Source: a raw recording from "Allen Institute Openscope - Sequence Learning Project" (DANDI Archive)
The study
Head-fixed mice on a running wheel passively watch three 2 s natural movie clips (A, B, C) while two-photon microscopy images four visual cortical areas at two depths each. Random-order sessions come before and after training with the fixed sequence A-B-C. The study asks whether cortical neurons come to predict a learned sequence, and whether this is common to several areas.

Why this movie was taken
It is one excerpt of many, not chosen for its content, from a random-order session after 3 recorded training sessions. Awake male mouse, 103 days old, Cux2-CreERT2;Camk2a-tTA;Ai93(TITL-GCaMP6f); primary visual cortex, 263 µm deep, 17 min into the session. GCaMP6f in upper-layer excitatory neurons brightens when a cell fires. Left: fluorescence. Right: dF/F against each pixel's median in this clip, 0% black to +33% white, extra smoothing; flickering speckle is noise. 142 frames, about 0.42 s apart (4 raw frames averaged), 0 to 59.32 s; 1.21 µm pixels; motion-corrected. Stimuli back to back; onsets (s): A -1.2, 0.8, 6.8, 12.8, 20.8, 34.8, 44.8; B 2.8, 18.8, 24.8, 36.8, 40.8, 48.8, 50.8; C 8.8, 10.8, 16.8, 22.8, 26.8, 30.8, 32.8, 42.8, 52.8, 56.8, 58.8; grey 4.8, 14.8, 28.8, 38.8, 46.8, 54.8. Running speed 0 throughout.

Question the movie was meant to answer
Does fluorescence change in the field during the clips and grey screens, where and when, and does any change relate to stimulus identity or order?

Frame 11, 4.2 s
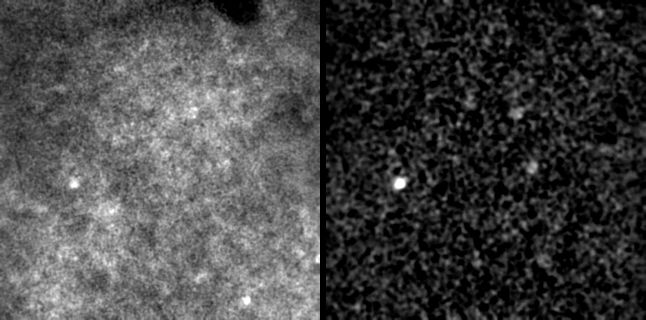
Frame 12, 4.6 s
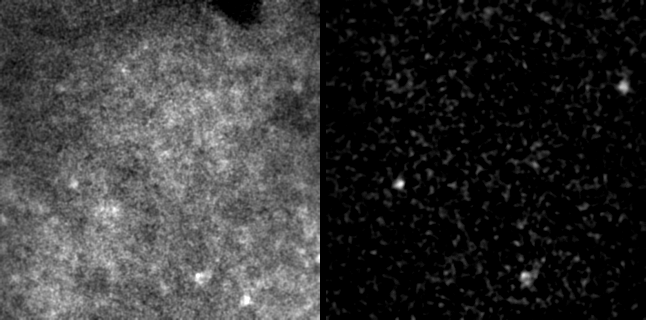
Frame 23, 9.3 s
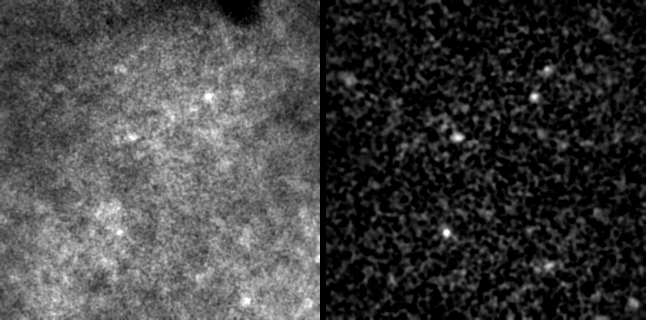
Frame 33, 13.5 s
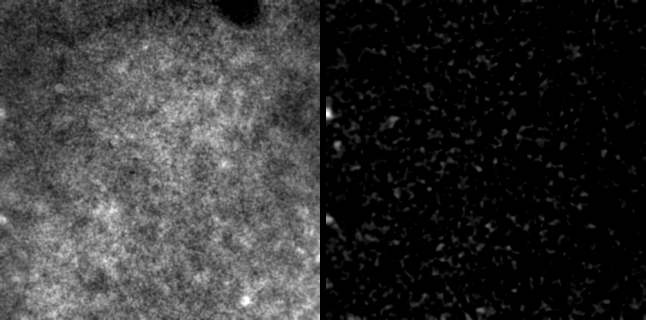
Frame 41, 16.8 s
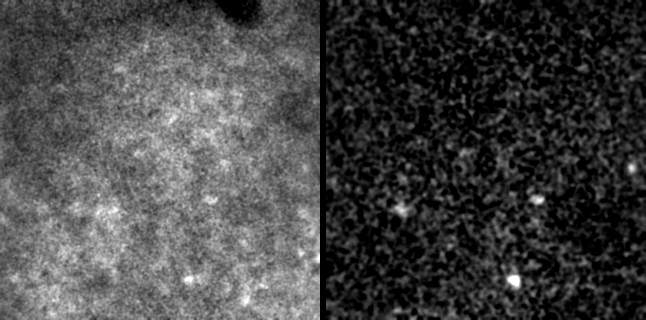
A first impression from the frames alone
Faint patches once treated as possible noise recur at the same moment of clip B. Seen: the two faint patches at 4.2 s, 1.4 s into B, return at what look like the same positions at 20.2 s, again 1.4 s into B. The lower one appears a third time at 52.2 s, also 1.4 s into B. The upper one overlies the mid-field soma that fires strongly in C. Inference: the lower patch is probably a weakly driven or slightly out-of-focus cell locked to this B scene. It is still present at 52.2 s, when many other locked cells have dropped out. The mid-field cell would then be driven strongly by one scene in C and weakly by one in B. A layer of weak, reliable responses may therefore lie just above the speckle, so counting only bright somata would overstate sparseness and clip selectivity.

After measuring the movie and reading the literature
A faint V1 spot repeats with one clip
A cell-sized spot barely brighter than the image noise in one mouse's visual cortex brightened 1.2 to 1.9 seconds into the same movie clip in 6 of 7 showings, and again in 7 of 7 five days later, but only weakly in a session two days earlier.

What could not be tested comes first: whole-session reliability, focus depth and spiking are not available, so why the patch is faint is open.

The lower patch is a real clip-locked event. It rose 1.2-1.95 s into clip B above every other presentation in 6 of 7 showings (p=2e-5). With the reader's three trials removed, the other four still give p=0.0005. It is as wide as an ordinary soma, 12 um, and motion, focus and field-wide brightening do not explain it. At 52.2 s the brightest spot nearby is an unrelated one-off about 46 px away; the lower patch is weakly up as well.

Two other excerpts show the same field of the same mouse, matched at six landmarks. Five days later, at the pre-set position, 7 of 7 B presentations exceed all others (p=2e-5). Two days earlier, in the training session, the effect is weak: p=0.006, 2 of 10 B above all others, best response 3 px off, and rank 21 of 297 time shifts. One cell with a fixed clip time and varying strength is the simplest inference, for one cell in one mouse.

The upper patch is the strong C cell (footprint r=0.93), active in 7 of 10 C presentations. It joined in 3 of 7 B, the first three, which is not reliable (p=0.16). It was silent in the other two sessions; drift and a plane difference of about 8 um cannot be told apart.

A layer of such cells is only partly supported. With all bright sites masked, clip-locked structure repeats within three sessions and between the main session and each of the other two (r 0.04-0.07), but not between those two (p=0.19), and a stricter mask weakens two of the comparisons. In other mice it exceeds all shuffles in 2 of 3, with small r, 0.04 and 0.03. Single weak sites barely exceed shuffle and do not repeat across sessions, although the search recovers half to three quarters of injected sites. That bright-soma counts overstate sparseness is plausible in direction; its size, and the effect on clip selectivity, were not measured.

Faint cells are not shown to be more stable than bright ones: the brightest B-locked site repeated five days later more strongly than the faint one.

The result is ordinary. This mouse line is known to hide most one- and two-spike events in population imaging (PMC8060029), and V1 movie responses keep their timing over weeks while gain varies (PMC8397750). No source paper was found. What is new is one faint source seen to do this.

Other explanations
1. Shot noise or reader selection: excluded for the lower patch by held-out trials (p=0.0005) and the same position in another session; likely true of most other faint speckle. About 2%.
2. Clip-locked image motion or focus change: shift at most 0.27 px, correlation with signal -0.01 to 0.18, focus index 0.773 in the B window vs 0.775 overall. About 2%.
3. Neuropil or field-wide brightening: the field rises 0.9% in the B window; signal is surround-subtracted and falls to ring level by about 8 px. About 4%.
4. Defocused strong cell rather than weakly firing cell: not separable here. FWHM no wider than bright somata argues only mildly against it. About 35%, within the main explanation.
5. Upper patch in B is spontaneous, state-dependent, or a tail of C firing: 4 of 7 B show nothing. A tail cannot explain 4.2 or 26.5 s (no strong C just before) but may add at 20.2 s. About 45%.
6. Layer signal leaks from bright cells: the first masked test had surround halos and was replaced; dim edges beyond 8 px, and cells just under the mask threshold, remain. The weaker result at the z 4.5 mask fits this in part. About 30%.

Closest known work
Nearest: PMC8397750 (Xia 2021, opened, passages): V1 natural-movie responses are sparse episodes, precise in time across weeks but unstable in gain. Same: fixed clip time, amplitude differing by session. Differs: segmented neurons and a 30 s movie. Left as new: only this one unsegmented faint source.
PMC8397766 (Marks & Goard 2021, opened): movie-response drift; stronger events more stable on average; many cells have several events.
PMC8060029 (Huang 2021, opened, passages): same mouse line among others; under population-imaging conditions often <10% of 1-AP and about 20-30% of 2-AP events are detected. It already makes the general point that bright-event counts miss firing; no clip-locked repetition.
PMC7018721 (Yoshida & Ohki 2020, opened, passages): 2.5% of V1 cells respond per image with a 10% amplitude threshold, while most neurons are involved; static images.
PMC5289925 (opened, passages): weakly responding cells more labile over 14 days (size tuning).

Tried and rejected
Single-site search for weak reliable cells: near shuffle, no cross-session repeat; sensitivity checked by injection. First masked map correlation: rejected for surround halos, redone. Bright spot at 52.2 s as the third occurrence: another place, 1 of 7 B. Motion and focus. Upper cell in other sessions: no response. Faint cells as more stable than bright: contradicted. Order dependence: too few trials per predecessor. Session-wide average proposed by the reader: not possible. 
Processing: 4-frame averaging (0.42 s) sets the timing precision, about 0.2 s, and 8-bit scaling and smoothing limit amplitude accuracy; neither can create clip-locked repeats at one position. The 1 min excerpts were not chosen for content, but reliability over whole sessions is unknown. The main result was measured on the left fluorescence panel, not on the dF/F display.

